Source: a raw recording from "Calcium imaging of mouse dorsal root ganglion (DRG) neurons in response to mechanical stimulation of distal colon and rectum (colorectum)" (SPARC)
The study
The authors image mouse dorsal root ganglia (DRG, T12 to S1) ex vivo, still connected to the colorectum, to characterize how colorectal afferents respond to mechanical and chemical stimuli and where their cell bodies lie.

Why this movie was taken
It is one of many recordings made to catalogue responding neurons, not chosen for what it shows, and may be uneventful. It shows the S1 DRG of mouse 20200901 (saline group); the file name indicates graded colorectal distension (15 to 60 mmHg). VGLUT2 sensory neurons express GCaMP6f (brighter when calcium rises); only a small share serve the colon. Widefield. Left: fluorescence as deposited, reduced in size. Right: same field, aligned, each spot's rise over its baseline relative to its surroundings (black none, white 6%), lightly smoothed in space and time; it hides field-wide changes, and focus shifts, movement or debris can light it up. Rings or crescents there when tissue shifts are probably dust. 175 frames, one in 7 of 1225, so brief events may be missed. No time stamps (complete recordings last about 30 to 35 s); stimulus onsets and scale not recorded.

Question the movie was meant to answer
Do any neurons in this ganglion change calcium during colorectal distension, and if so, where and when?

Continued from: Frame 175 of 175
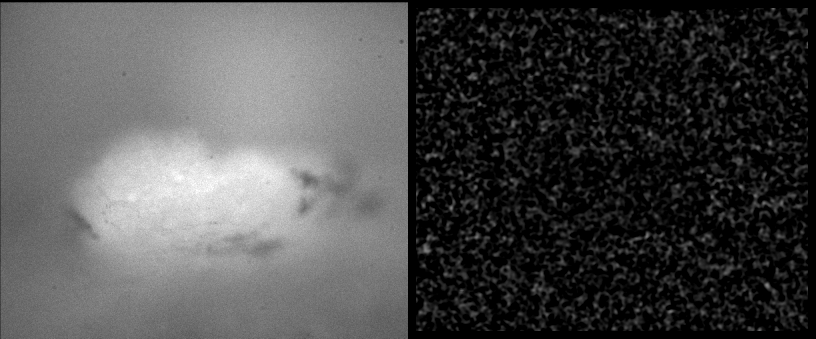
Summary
Dorsal root ganglion neurons carry signals from the body to the spinal cord. In a colorectal afferent, wall stretch should open mechanosensitive channels and trigger spikes. If these invade the soma, calcium enters and GCaMP6f brightens, then fades as calcium is cleared.

Times assume 30 to 35 s overall. The ganglion made four abrupt, held excursions in one direction, starting near 2, 7 to 8, 13 to 15 and 18 to 21 s. Each lasted about 4 to 5 s, and they grew from about half to one and a half times the width of a bright presumed soma. They probably mark the four distension steps. Below the end strands, beyond the clear cell-body mass, a probable out-of-focus neuron flickered late in the second excursion, brightened late in the third, stayed raised between the third and fourth, and peaked at about 4.5% above its surroundings near 21 to 24 s. It had recovered by 23 to 27 s. A second, smaller probable neuron, within the mass above the lower marginal strands, flickered in the third excursion and rose to about 2.5% during and just after the fourth. Other resolvable neurons, including two bright presumed somata, stayed quiet.

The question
Probably yes: two neurons change calcium, both most strongly around the fourth excursion (frames 106 to 129). The larger signal is at frames 58 to 61, 84 to 117 and, strongest, 118 to 134. Movement alone does not explain it. It is present at frames 101 to 105, when the ganglion sits where it does after frame 140 with the signal gone, and absent at frames 74 to 82 despite displacement. The smaller one (frames 75 to 85 and 108 to 137) peaks at frame 131, as strand and dust signals collapse.

The link to distension is inferred. The excursions (frames 10 to 31, 41 to 64, 73 to 96, 106 to 129) match four 5 s steps of 15, 30, 45 and 60 mmHg used in a very similar preparation (PMC6513768). Another recording of this ganglion moves at nearly the same frames. There the larger cell's site rose only weakly, by about 1.5%, and only around the fourth excursion, so the response is not securely reproduced. No pressure was recorded, and weak, deep or brief responses could be missed.

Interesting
1. The larger responder strengthens with each excursion after a silent first one. If these are rising pressures, that resembles a high-threshold afferent, a class making up 45.5% of S1 colorectal afferents in that preparation (PMC6513768). Yet its rises start about 2 s or more after the tissue moves and it stays raised in one gap, so spontaneous firing or summed input remains possible (fairly confident of a neuron, low confidence in its class). Repeated steps in shuffled order, with and without lidocaine on the nerve, would test this.

2. The ganglion's movement may serve as a record of the stimulus: jumps at a fixed spacing of about 6 s, growing offsets, slow creep within each, and incomplete return at the end suggest the filling colorectum pulls on the nerve and yields (fairly confident of the timing, moderately of the cause). Recording gut pressure alongside, and clamping the nerve between gut and ganglion, would show whether the pull is transmitted and whether it alone can excite the neurons.

3. The smaller responder brightens just after the largest pull is released. It could be afterdischarge, an off-response to falling stretch, or axonal tugging (low confidence). Faster sampling at its focal depth, with separate pressure release and nerve movement, would distinguish these.

